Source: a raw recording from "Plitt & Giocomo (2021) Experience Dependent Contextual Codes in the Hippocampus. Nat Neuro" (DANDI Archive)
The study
Head-fixed mice run virtual linear tracks whose appearance is blended between two extremes (morph 0 and 1), to ask how prior experience shapes CA1 coding of position and context. Rare morph mice trained largely on the extremes; frequent morph mice saw all morphs equally often.

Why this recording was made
One of many sessions; the excerpt was not chosen for what it shows. Awake male frequent morph mouse F2 (CaMKII-cre hemizygous), CA1 pyramidal layer, two-photon through an implanted cannula. Excitatory neurons express GCaMP6f (AAV1-CAG-FLEX), brighter as calcium rises. Left: fluorescence. Right: same field, rise above each pixel's clip median over local noise; active cells are bright spots, fine speckle is noise. 140 frames, 0-44.95 s, about 0.32 s apart (five raw frames averaged, 2x2 binned, rigidly aligned, smoothed over neighbouring frames), so fast events are blurred and steady brightness is absent at right. Scale not recorded. Laps: 2.8-14.9 s (morph 0.25), 17.5-28.8 s (morph 1), 40.0 s to past the end (0.75). Rewards 8.7 and 45.0 s; licking 7.5-10.6, 22.2-24.6, 25.8-27.5, 43.5-44.9 s. Mean speed is lowest at 8-10 s (8 cm/s); the mouse also runs between laps.
Question: which cells brighten, when, and does this relate to lap, track position, morph, running or reward?

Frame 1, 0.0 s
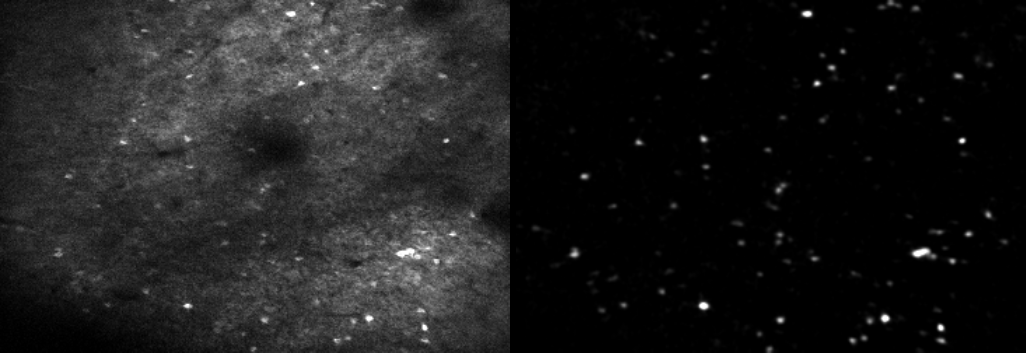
CA1 pyramidal neurons carry the animal's position and context through which of them fire. A place cell fires in bursts as the mouse crosses its field, and each burst lets calcium in through voltage-gated channels, so GCaMP6f brightens within a fraction of a second and fades more slowly. In CA1 generally, neighbouring somata often code unrelated places, and many cells stay silent in any one environment. The experiment asks whether the active set changes gradually or abruptly as the track is blended between two extremes, in a mouse that has seen all blends equally often.

At this moment the mouse is between laps, almost 3 s before the morph 0.25 track begins, yet the network is already active. Several dozen compact, soma-sized spots scattered through the layer stand above their own medians, while most of the packed layer stays near baseline, as expected of sparse firing. The strongest is an elongated spot in a brighter patch of the layer, probably two or more adjoining cells active together. The dark gaps are probably vessels or their shadows.

These cells may be firing with running between laps, with the intertrial setting, or in a synchronous population event. One frame cannot separate these, or link any cell to position, morph or reward.

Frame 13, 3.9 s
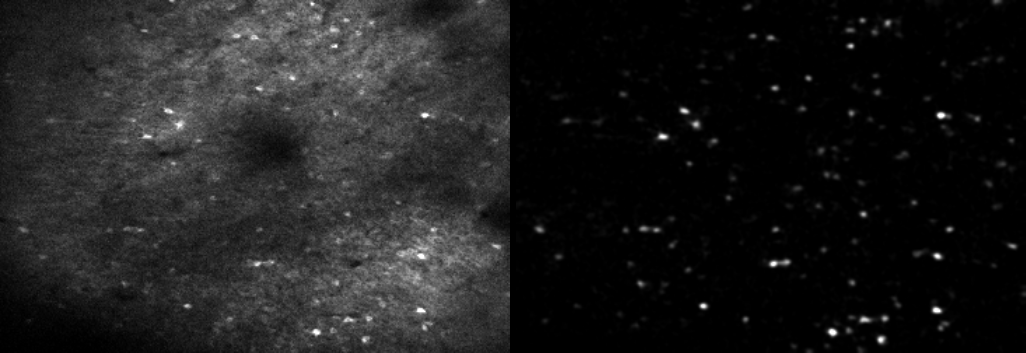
The active set is being replaced cell by cell as the mouse leaves the intertrial period and enters the morph 0.25 track at 2.8 s. The elongated group that dominated earlier fades over about 3 s, longer than GCaMP6f decay after a single brief burst would usually take, so its cells probably kept firing for a while. Just below the centre of the layer, one soma is bright by 1.3 s, an adjacent one joins by 2.6 s, and by 3.9 s the first has dimmed while the second stays bright.

This turnover starts before the lap, so track onset alone cannot drive it. Other cells come on around entry: one toward the vessel-side edge, faint at 2.6 s, is strong by 3.2 s, and a small cluster on the opposite side of the central dark gap brightens at 3.9 s. These could be place cells with fields near the track start, but one pass cannot show that. Such staggered timing argues against a single synchronous event explaining the earlier activity.

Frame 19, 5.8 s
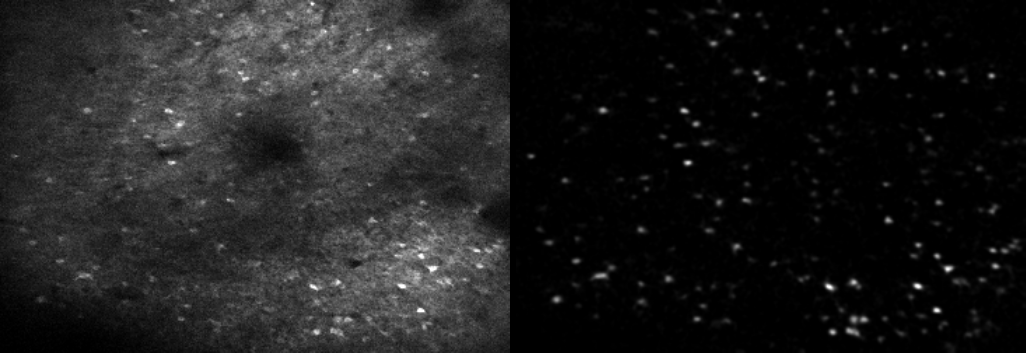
CA1 activity passes from one group of cells to the next as the mouse runs further into the morph 0.25 track, before any licking or reward. The cell toward the vessel-side edge and the pair below the centre of the layer, both strong at 3.9 s, fade to near baseline by 5.8 s. As they decline, a soma between them and the brighter patch emerges at 4.2 s, peaks around 4.9-5.2 s and dims, and a neighbour follows almost the same course. By 5.5-5.8 s another set takes over within the brighter patch.

Overlapping transients of about 1-2 s, each cell with its own onset, are what successive place fields would produce, although cells tuned to elapsed time or distance run would look similar. Not every cell follows this pattern: two in the cluster beside the central dark gap outlast their third member, perhaps through broader fields or repeated bursts. The faint spots aligned in a row late on may partly reflect brain motion during scanning, so I would not count them as newly recruited cells.

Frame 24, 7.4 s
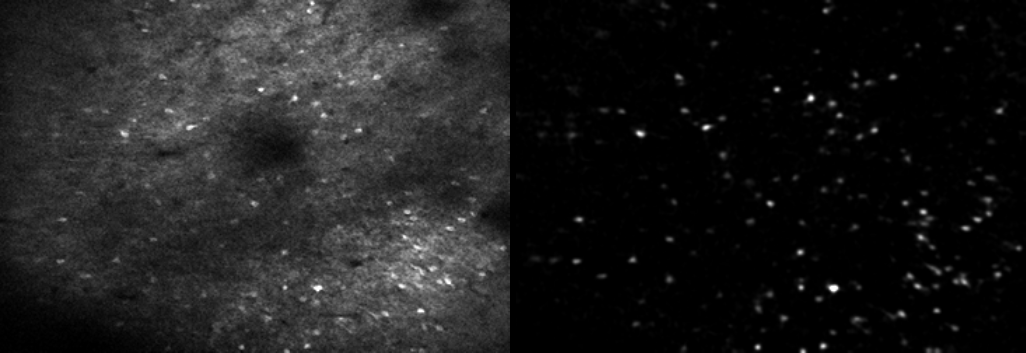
The active set keeps turning over as the mouse nears the reward region, and the new cells come on before the first lick at 7.5 s. In the brighter patch, one soma strong at 5.8 s fades by about 6.8 s while an adjoining pair rises to a peak near 6.5-6.8 s. Two somata toward the vessel-side edge peak around 6.5 s and give way to others nearby. The cluster beside the central dark gap largely fades, and two somata on that side become strong at 7.1-7.4 s.

Licking and reward delivery therefore cannot have triggered these onsets; position, slowing or reward anticipation remain possible. Neighbours that differ in timing fit CA1's usual lack of a spatial map across the layer, so the local runs of onsets need not reflect spread between cells. One bright spot at the patch's edge persists and strengthens, through repeated bursts or perhaps an adjoining cell joining in. A few oblique streaks may be proximal dendrites.

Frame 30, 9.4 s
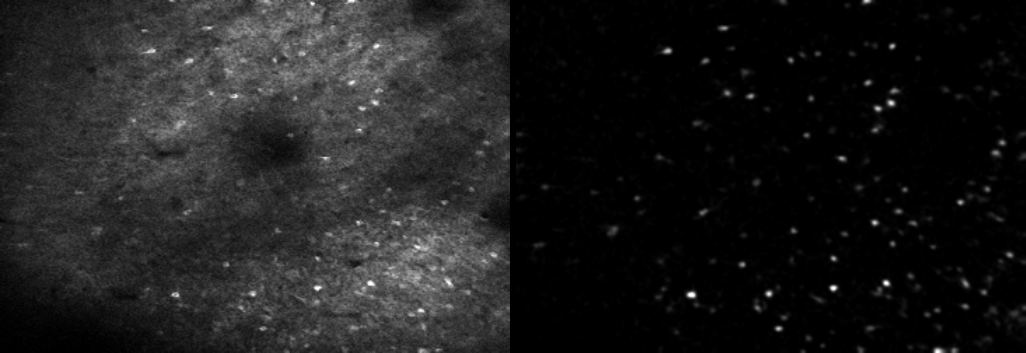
CA1 activity keeps passing between cells as the mouse slows, licks and collects its reward, with no layer-wide surge at delivery (8.7 s). A tight cluster of somata beside the brighter patch switches on at 7.8 s, is strongest around 8.1-8.4 s and is fading by 9.1 s. A soma toward the vessel-side edge peaks near 8.4-8.7 s. Both rise before reward, so they fit reward-zone position, licking, slowing or anticipation better than delivery itself.

Other cells follow the reward closely: one soma well outside the patch goes from faint at 8.7 s to among the brightest at 9.4 s, and a pair beyond the central dark gap strengthens over the same period. These could be reward-responsive, but frame smoothing blurs their onsets, and position just past the reward is an equal candidate. The persistent soma at the patch's edge stays bright throughout, probably from repeated firing. Turnover continues despite slow running, so more than distance covered may be driving it, although small fields could also explain this.

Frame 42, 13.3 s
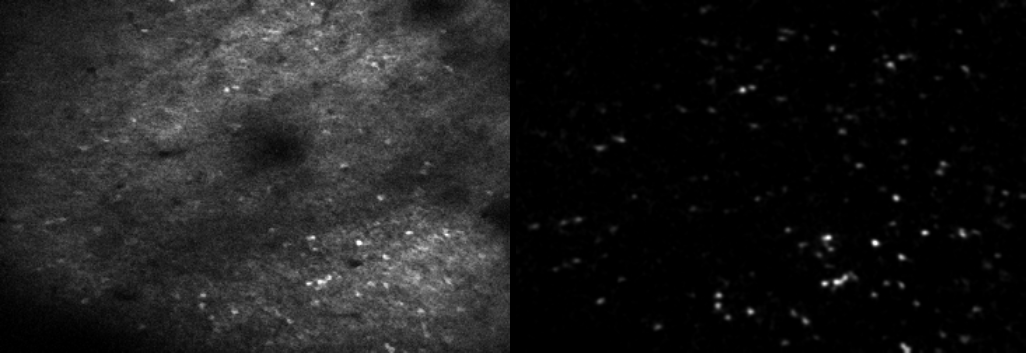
The CA1 population passes through a lull after the reward, the deepest of the clip so far, then starts a new sequence as licking ends. At 10.0-10.7 s most cells active around reward have faded: about 20 bright somata remain, against about 50 at 9.4 s. The soma that brightened just after delivery falls to roughly half by 10.3 s but rises again at 10.7-11.0 s, so it probably fired a second time around the last lick (10.6 s). CA1 place cells generally fire less during slow movement and consumption, and the mouse averages 8 cm/s at 8-10 s, so the slowdown probably contributes, although a stretch with few fields would look similar.

Recruitment resumes around the last lick, while the mean speed at 10-12 s is still only 20 cm/s. A soma bordering the brighter patch appears faintly at 10.7 s, is strong at 11.3-12.0 s and wanes by 13.3 s. An elongated soma within the patch peaks near 12.0 s; another cell is strong from 12.6 s, and a tight cluster is still building at 13.3 s. Staggered onsets without reward fit successive place fields late in the lap, with elapsed time and distance still possible.

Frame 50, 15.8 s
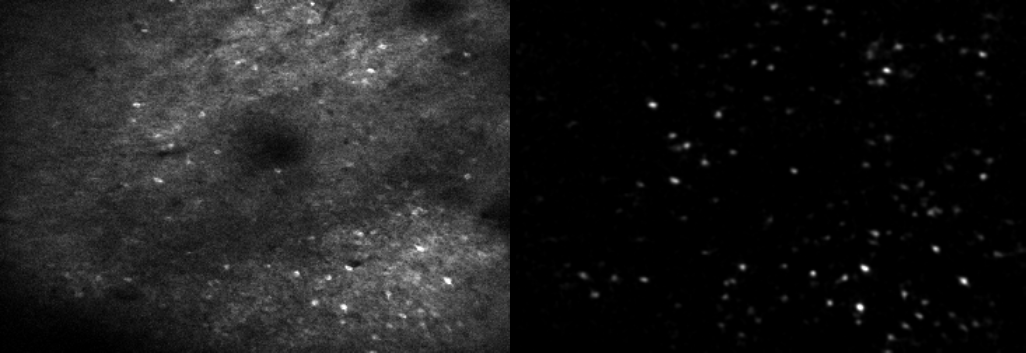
CA1 hands over from a late-lap set of cells to a new one as the mouse leaves the morph 0.25 track at 14.9 s, and the handover is staggered across the boundary. The tight cluster in the brighter patch peaks around 13.9 s, and its longest-lasting member is still near its peak at 14.6 s and about half as bright by 15.8 s. By 14.2 s, a soma beyond the central dark gap and others within the patch are strong, while the mouse is still on the track. Most of these fade by 15.5 s, but one in the patch stays bright across the track's end, so its firing, or its slow GCaMP6f decay, outlasts the lap.

After the exit, other cells take over: at the patch's lower edge one soma gives way to its immediate neighbour, which is among the brightest by 15.8 s, and a scattered group beside the central gap becomes prominent. The number of active cells barely changes across the boundary. These fit intertrial coding, but continued running, distance and elapsed time remain possible. With no lick or reward here, neither is needed to drive turnover.

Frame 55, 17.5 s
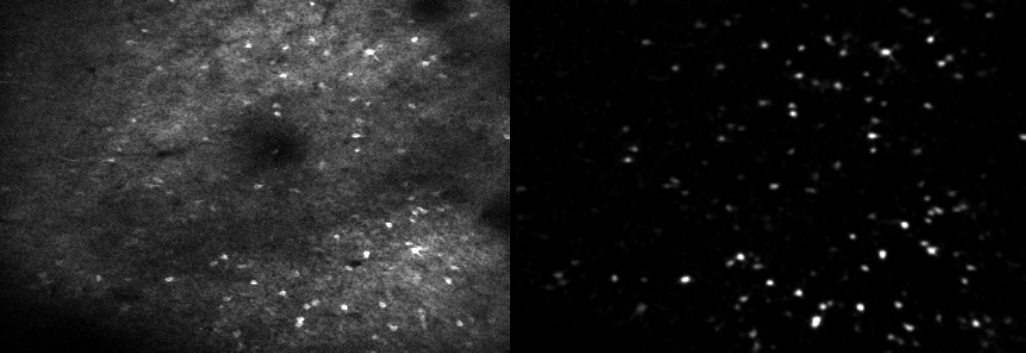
CA1 recruits more cells than it releases as the mouse runs the last stretch between laps, so the active set grows just before the morph 1 track begins at 17.5 s. The scattered group beside the central gap fades by about 17 s. In the brighter patch, one soma rises at 16.2 s, peaks at 16.5-16.8 s and dims as two neighbours come on in turn, at 16.8 s and 17.1-17.5 s. Near the patch's lower edge, another soma appears at 16.5 s and becomes one of the brightest.

From 16.8 s, cells beyond the central gap join, including a pair bordering it. Onsets spread over about a second argue against one synchronous burst, and most precede track entry by more than frame smoothing explains, so morph 1 cues need not have triggered them. Running speed, intertrial position or anticipation of the track could. The soma prominent at 15.8 s stays bright, probably through repeated firing.

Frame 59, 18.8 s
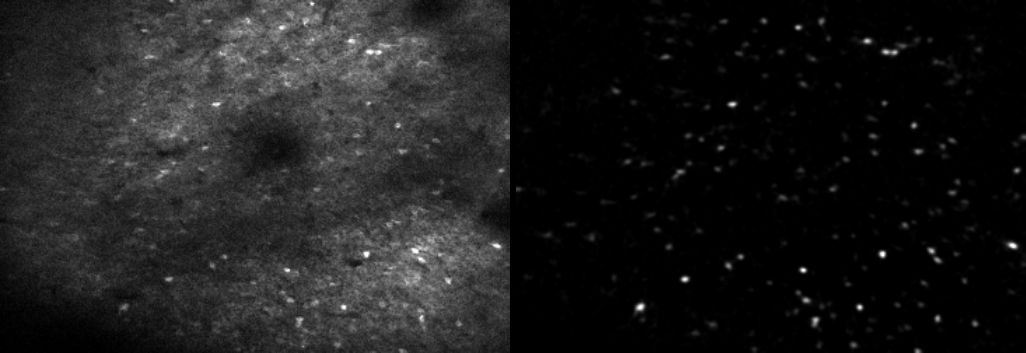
CA1 recruits few new cells as the mouse enters the morph 1 track, so the active set shrinks. Onsets fall from about 24 per second just before entry to about 8 per second at 17.8-18.1 s, while cells already active fade at about their usual rate. Many cells bright at 17.5 s, in the brighter patch and beyond the central gap, therefore dim over about a second without being replaced. A pause in recruitment explains this better than a coordinated shutdown. Onsets were similarly few around entry to the morph 0.25 track, so the start of the track may simply hold few fields; a switch from intertrial to track coding is also possible.

The recruits are staggered. A soma outside the patch builds from 17.8 s, and others beside the central gap and at the vessel-side edge become prominent by 18.8 s. The vessel-side soma is the one that fired at 4.2-4.5 s, at a similar distance (roughly 60-80 cm) along the morph 0.25 track. That fits a place field kept across two morphs, or firing at a fixed time after entry. A few somata in the patch persist across entry, probably still firing, so the replacement is incomplete.

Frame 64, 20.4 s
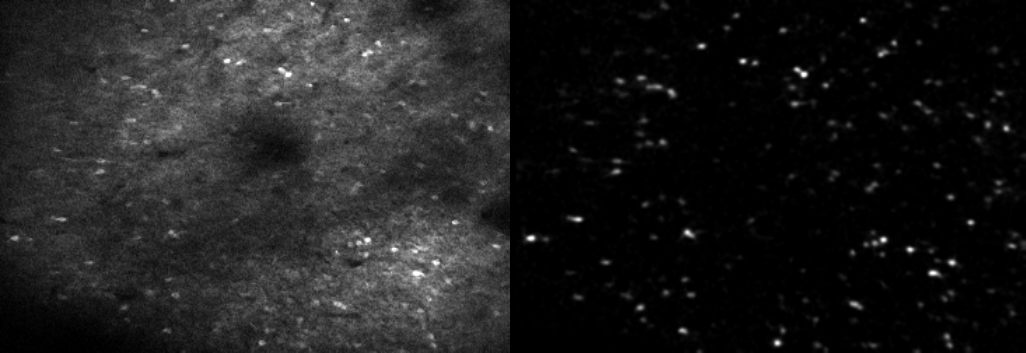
CA1 passes through a short dip about 2 s into the morph 1 track and then brings on a new set, many of its cells within about 0.6 s of each other. The early-lap cells let go first: the soma beside the central gap fades from 19.1 s and is nearly gone by 20.0 s, the strong soma outside the brighter patch dims, and several within the patch decline, leaving few very bright cells at 19.7 s.

One group bridges the dip. Adjoining cells on the far side of the gap from the patch emerge at 19.1 s, are clear by 19.4 s and persist to 20.4 s, probably through continued firing. Around 20.0 s others rise together: two pairs beyond the gap, a soma in the dimmer margin and, by 20.4 s, a cluster at the patch's edge.

Licking starts only at 22.2 s, so it did not trigger these onsets. Their closeness could reflect fields crowded near one landmark or, less likely during running, a population burst; one pass cannot decide.

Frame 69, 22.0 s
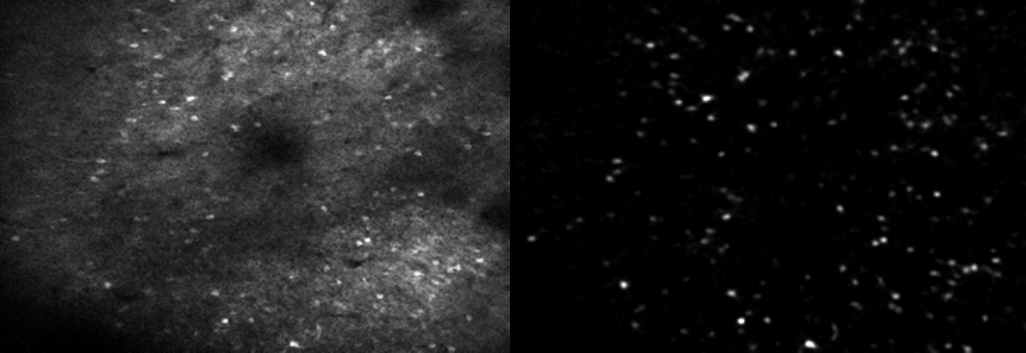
CA1 returns to staggered, cell-by-cell turnover in mid-lap on the morph 1 track. The cells that rose together around 20.0 s do not switch off together: the two pairs beyond the central gap fade by about 21.3 s, while two somata in the cluster at the patch's edge are still visible at 22.0 s. Different durations weaken the population-burst reading and favour overlapping fields of unequal width, though repeated bursts could also prolong single cells.

On the side of the gap away from the patch, two adjacent somata brighten sharply at 20.7 s, peak near 21.0 s and decline together. Nearby, one soma peaks at 20.7 s, its neighbour at 21.3 s, and a third rises from 21.0 s and stays strong; another small group becomes prominent by 21.7 s. Other somata well outside the patch also brighten by then.

These onsets precede licking at 22.2 s, so position or approach to the lick zone could drive them, but licking itself could not.

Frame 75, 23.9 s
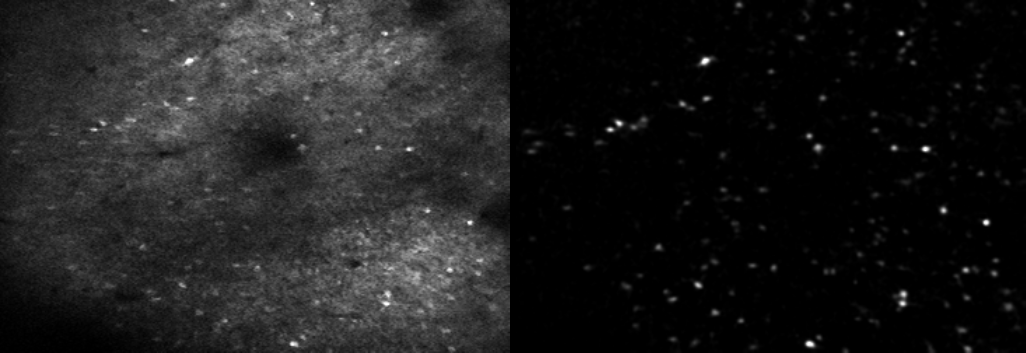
CA1's active set thins while the mouse licks without a reward, and a few new cells take over. At 22.3-22.6 s, just after licking starts at 22.2 s, many somata in the brighter patch are still active, but most have faded by 23.6 s. Licking therefore brings no layer-wide surge. About 70 bright somata fall to about 40, a far milder thinning than the lull after the earlier reward, when about 20 remained; the stronger slowing there, or consumption, may account for the difference.

Turnover stays staggered. Beside the central gap, an elongated group, perhaps adjoining somata, peaks near 22.6 s and fades. A strong soma holds until about 23.3 s, then dims as another nearby becomes one of the brightest by 23.9 s. A small cluster toward the dimmer margin builds from 23.0 s, a vessel-side soma from 23.3 s and a pair in the patch from 23.6 s. One soma at the field's margin stays bright throughout, probably through repeated firing.

That late-rising soma, and another peaking at 23.3 s, also fired at 8.1-8.4 s on the morph 0.25 lap, at similar positions (about 275 cm then, 280-300 cm now). They peaked before that reward and fire here without one, so position or licking explains them better than reward.

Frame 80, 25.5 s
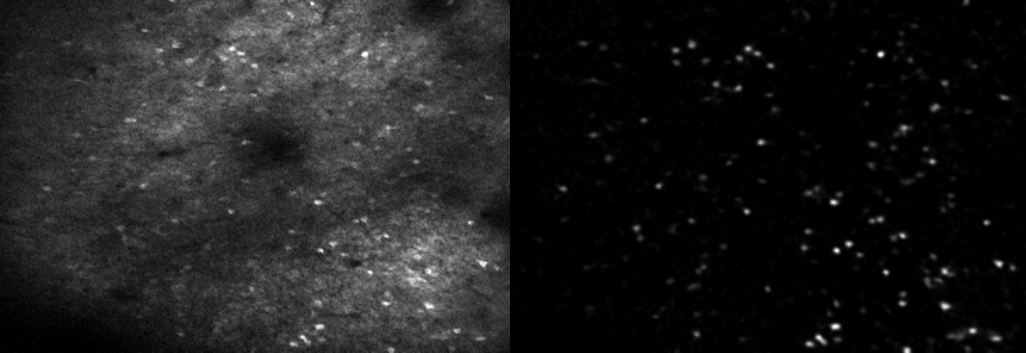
CA1 refills its active set in mid-lap as the mouse's first licking bout on the morph 1 track ends, reversing the thinning seen at 23.6 s. In the brighter patch, two adjacent somata appear faintly at 24.3 s and are strong by 24.6 s, when a third soma at the patch's margin joins, peaking at 24.9-25.2 s. A vessel-side cell rises from 24.6 s, and another lower in the patch builds from 24.9 to 25.5 s. Meanwhile the stacked pair and the vessel-side soma active during licking decline gradually.

Beyond the central gap, the strong soma and the aligned group fade by about 25.2 s as others nearby brighten.

Activity also resumed around the last lick on the morph 0.25 lap, so the end of licking may favour recruitment. Faster running is an unlikely cause, because mean speed at 24-26 s (27 cm/s) is the lowest of this lap. The first onsets slightly precede lick offset and the rest are spread over a second, which fits successive place fields better than one offset trigger. None follows a reward, and the next lick comes only at 25.8 s.

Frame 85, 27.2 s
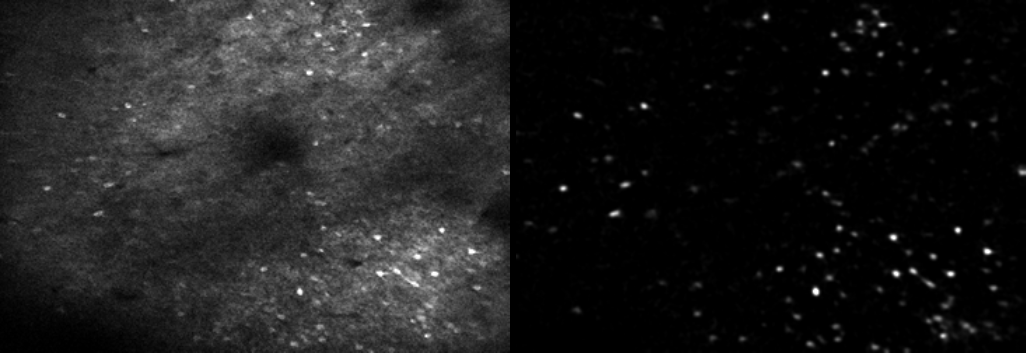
CA1 keeps replacing active cells through the second unrewarded licking bout on the morph 1 track, without the marked thinning seen during the first. Licking alone therefore does not quiet the population; slowing or sparse fields remain possible explanations for the earlier lull.

In the brighter patch, one soma fades as its close neighbour rises from 25.9 s and stays strong to 27.2 s. Another soma, faint at 25.5 s, peaks near 26.2 s and then dims, while one at the patch's margin appears at 26.2 s and is among the brightest by 26.8 s. Others join at 26.8-27.2 s. The low cluster active earlier is nearly gone by 26.8 s. A thin process emerging from 26.5 s is probably a dendrite filling with calcium.

Several somata in the dimmer margin also become prominent by 26.8 s. Some rises coincide with lick onset (25.8 s), but the spread across the bout better fits successive place fields or elapsed time.

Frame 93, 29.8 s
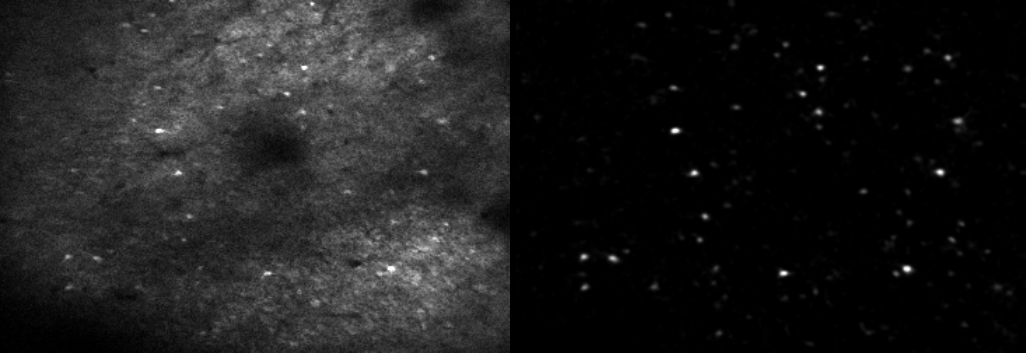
CA1 shuts down most of its late-lap set before the morph 1 track ends at 28.8 s, then brings on a smaller, different set just after. Most somata bright at 27.5 s, in the brighter patch and elsewhere, dim by 28.1 s and keep fading, as does the thin process. Two things combine: new onsets almost stop, to about 3 per second at 28.5 s, and a larger share than usual of the active cells end together, so the end of a partly shared burst is possible. Bright somata fall from about 58 to about 18 at 29.1 s, as few as after the reward. The mouse is running at about 30 cm/s without licking, so near-stopping and consumption are not needed for such a lull. The decline also follows the last lick (27.5 s), which weakens the idea that lick offset itself favours recruitment.

Replacement is partial at first: a soma in the dimmer margin is strong from 28.1 to 28.8 s. By 29.4 s, widely scattered cells are prominent: one beside the long-lasting patch soma, which has dimmed, one toward the vessel-side edge and two beyond the central gap. Leaving the track could drive this set, but intertrial running or elapsed time could too. The first track exit brought no such lull, so exit alone does not empty the active set.

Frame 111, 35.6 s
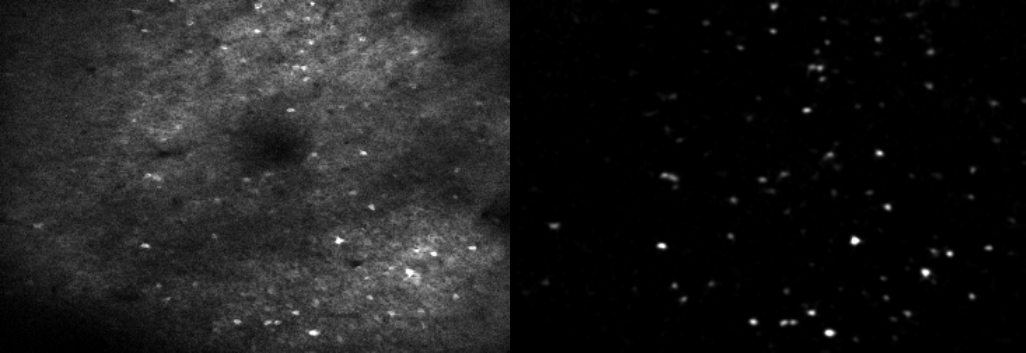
CA1 keeps cycling through cells for almost 6 s between tracks, with no track, licking or reward, so none of these is needed to sustain turnover. This gap (28.8-40.0 s) is far longer than the first (2.6 s), which makes the progression easier to see. The cells prominent just after the track exit are largely gone by 32.7 s, so they fit a response to leaving the track better than a code for the whole intertrial period.

Successors come on in turn. In the brighter patch, a tight cluster of somata peaks near 31.7 s and fades by 33.6 s. A soma beside the patch is strong at 32.7-33.6 s and wanes as its neighbour appears by 34.6 s and becomes one of the brightest at 35.6 s. Farther along the layer, one soma and an adjacent pair stay bright from 33.6 s, probably through repeated firing.

Running distance, elapsed time or unseen intertrial cues could each order this sequence. Synchronous bursts alone would not explain it.

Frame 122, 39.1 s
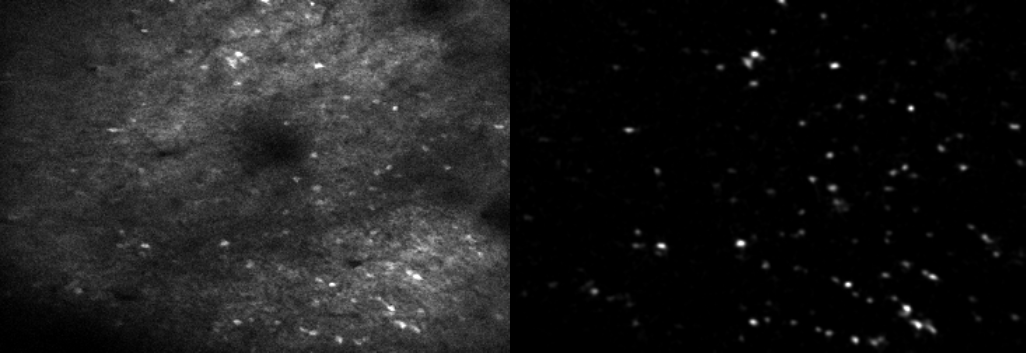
CA1 sustains its cell-by-cell turnover through the late part of the long interval between tracks, so an entire new set is active before the morph 0.75 track begins at 40.0 s. The soma beside the brighter patch, among the strongest at 35.6 s, declines over about 2 s. A close pair nearby emerges at 36.2 s, peaks near 36.9-37.5 s and is gone by 39.1 s; a second pair starts slightly later and fades similarly. In the patch, the bright soma is joined by its neighbour at 36.9 s, while lower cells take over, one peaking at 37.5-37.8 s and a cluster from 38.5 s.

Beyond the central gap, a tight group strengthens at 38.5-39.1 s. One soma far from the patch dims and brightens again, suggesting repeated firing or an overlapping neighbour.

These onsets precede track entry by about a second or more, so its cues cannot drive them. Intertrial position, distance run or elapsed time could, and for the latest cells, anticipation.

